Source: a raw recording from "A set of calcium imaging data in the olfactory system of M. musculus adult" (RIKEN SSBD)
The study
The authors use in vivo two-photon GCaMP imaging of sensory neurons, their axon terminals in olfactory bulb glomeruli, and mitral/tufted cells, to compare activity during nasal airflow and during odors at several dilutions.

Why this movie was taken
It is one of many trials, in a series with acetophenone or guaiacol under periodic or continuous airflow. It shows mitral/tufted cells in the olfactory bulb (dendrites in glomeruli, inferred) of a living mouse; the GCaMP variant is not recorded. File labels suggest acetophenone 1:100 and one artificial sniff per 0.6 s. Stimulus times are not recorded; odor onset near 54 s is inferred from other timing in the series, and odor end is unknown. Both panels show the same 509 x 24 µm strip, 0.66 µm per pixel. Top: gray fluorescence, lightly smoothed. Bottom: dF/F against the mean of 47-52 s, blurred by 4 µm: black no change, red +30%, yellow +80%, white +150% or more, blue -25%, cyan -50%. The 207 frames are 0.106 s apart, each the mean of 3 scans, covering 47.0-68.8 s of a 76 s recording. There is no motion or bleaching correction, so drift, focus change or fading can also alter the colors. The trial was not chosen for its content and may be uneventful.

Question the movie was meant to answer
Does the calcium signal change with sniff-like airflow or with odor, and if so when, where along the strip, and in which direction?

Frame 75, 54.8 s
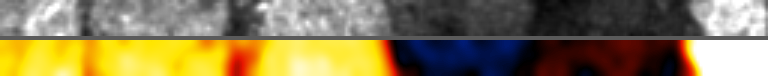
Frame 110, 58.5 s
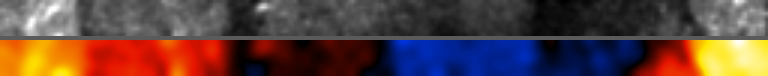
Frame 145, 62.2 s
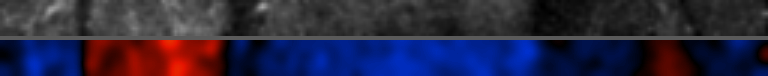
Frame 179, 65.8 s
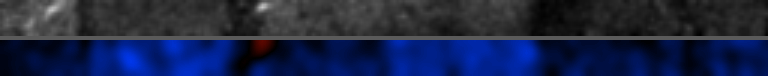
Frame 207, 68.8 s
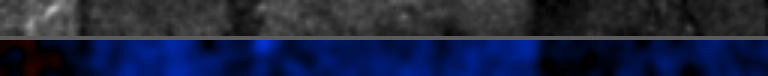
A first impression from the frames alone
Odor tail followed by a lasting loss of the sniff rhythm in one glomerulus. Seen: this domain stays elevated after the far-end and outermost domains have reached their means (61.3-62.2 s), crosses its mean near 62.7 s, then stays low to the end. The notes measure a swing of 2-3 points at 65.8 s against 17 before odor, with only about a third regained by 68.8 s, while other domains recover. Inference: the long odor drive may leave adapted receptors, depressed terminals or inhibited tufts, so a lingering odor could leave the glomerulus temporarily blind to airflow. Uniform bleaching does not explain the lost rhythm.

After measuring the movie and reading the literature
Odor leaves a glomerulus briefly deaf to sniffs
After a few seconds of odor, in all three sniff-like trials examined, one patch of the mouse smell center that normally pulses with each puff of air goes dim and loses most of its pulse, and only a third to a half is back about six seconds later; why is not known.

First, what could not be tested: sensory neurons were not imaged and no test pulse was given, so the mechanism is open; and the expected dose relation was not found.

What is seen is firm. Glomeruli in this strip pulse with each puff of air, 1.67 times a second, without odor. One of them, second from the left, swings by 33%. Acetophenone excites it, it outlasts its neighbors, and it then sinks almost 30% below its mean. Its pulse falls to about 3%, at the noise limit, and is back to about a third by 68 s. This holds in 3 of 3 periodic trials (residual 0.10, 0.17, 0.27): 12 of 12 early post-odor cycles are smaller than all 36 pre-odor cycles. The undershoot is in all six movies. The pulse is normal again before odor in the next file number.

Airflow had not failed, because two middle domains still followed it. The rhythm had not changed frequency, the fine texture was nearly unchanged, and averaging three scans passes 95% of such a rhythm. In-plane shift was under 0.1 µm.

The loss is not confined to one glomerulus, nor common to all that respond. Of 10 odor-excited domain-trials, 6 fall below half of their pulse, against 1 of 8 others; but those 6 are two domains seen three times each, and the most strongly driven domains are among the exceptions. One unexcited domain gains rhythm after acetophenone (1.70, 1.56).

Some comparisons favor weakened input. A domain at the same low mean keeps 52 of 79%. That domain loses more after guaiacol, which excites it under continuous flow, than after acetophenone (0.37 against 0.67), although it was inhibited in that guaiacol trial. The left domain loses its pulse while about 60% above its mean. Another fact favors inhibition in the bulb: the affected glomerulus keeps a 30% swing during odor and early in its tail, and loses it only as the tail ends. I put adapted or depressed input at 0.5 and bulb inhibition at 0.3.

The nearest paper I opened, PMC4585128, shows odor habituation of mitral/tufted glomeruli, attributed to sensory neurons. It tests odor pulses. I found no report of the odor-free airflow pulse vanishing after odor, but the probable source, Iwata 2017, could not be read. Imaging terminals in this protocol, with a test odor during the undershoot, would decide between nose and bulb.

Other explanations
Bulb inhibition of the tuft after odor (periglomerular, granule or feedback), about 0.3. For: B falls below its earlier troughs; its swing is present in the tail and vanishes as the tail ends; the undershoot also occurs without rhythmic flow. Against: A after guaiacol loses rhythm while elevated, though that is another domain and could have another cause.
Lingering odor saturating or antagonizing the receptor, about 0.12. For: long tails in B, and in A and E after guaiacol. Against: B is below baseline, so an excitatory tail is not saturating it.
Indicator nonlinearity as sole cause, about 0.05. Against: D at the same relative mean (-26%) keeps 52 of 79%; B's swing grows at constant mean. D is a different domain with different resting calcium, so nonlinearity may still exaggerate the loss.
Drift, focus, bleaching, blood or oxygen, about 0.03. Against: shift under 0.1 µm, unchanged fine texture, change bounded at the domain edges, swing recovering. Axial position was not measured directly.
Airflow stopping: C and D keep the rhythm in the same frames. Excluded as sole cause.

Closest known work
Nearest, opened: PMC4585128 (passages). After 30 s of odor, GCaMP2 mitral/tufted glomerular responses to later odor pulses fall to about 70% at 1 min and recover by 6 min, attributed mainly to receptor-neuron adaptation. Same: habituation of M/T glomeruli by odor. Differs: it tests odor pulses. Left as new here: the odor-free airflow rhythm of one glomerulus falls to 10-27% within about a second or two of its odor response ending and partly returns within seconds.
PMC8059884 (opened, passages): suppressed M/T calcium usually accompanies reduced glutamate input, adaptation being one offered cause. No post-odor airflow rhythm in those passages.
PMC7378796 (opened, passages): sniff-locking of receptor and projection neurons; no post-odor loss in those passages.
PMC4672005 (opened, passages): M/T adaptation over successive sniffs during odor.
PMC8369031 (opened, passages): review of synaptic depression and adaptation.
PMC7335155 (opened, passages): antagonism and inhibitory responses in receptor neurons.
PMC5179112 (not opened; abstract): inhibition follows each respiratory burst, within a cycle.
Patterson et al. 2013, 'odor afterimage' (from memory; cited in a check, not found): persistent post-odor activity.

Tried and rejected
Dose rule: not supported; drive, peak and post-odor mean do not predict residual swing. 'All odor-excited glomeruli go deaf': rejected, 6 of 10. 'Only one glomerulus': rejected, A and G also drop. Frequency change or sinusoid misfit: rejected by free-frequency fit, SD and per-cycle range. Low-calcium floor as sole cause: disfavored. Motion, clipping, repeated frames, texture loss: none that would explain it. Background offset: subtracting 5-17 units leaves about 0.10 in main and 0.18 in _76.
Processing: averaging 3 scans (0.106 s) passes 95% of a 1.675 Hz swing, equally before and after odor, so it cannot create the loss. The gray panel is not baseline-normalized, so the 47-52 s reference cannot create it. The clip ends at 68.8 s, so full recovery is unknown. A 24 µm strip cannot show a whole glomerulus or separate its tufts.
Not run, not possible here: terminals, pharmacology, test pulse, odor sensor, axial position.

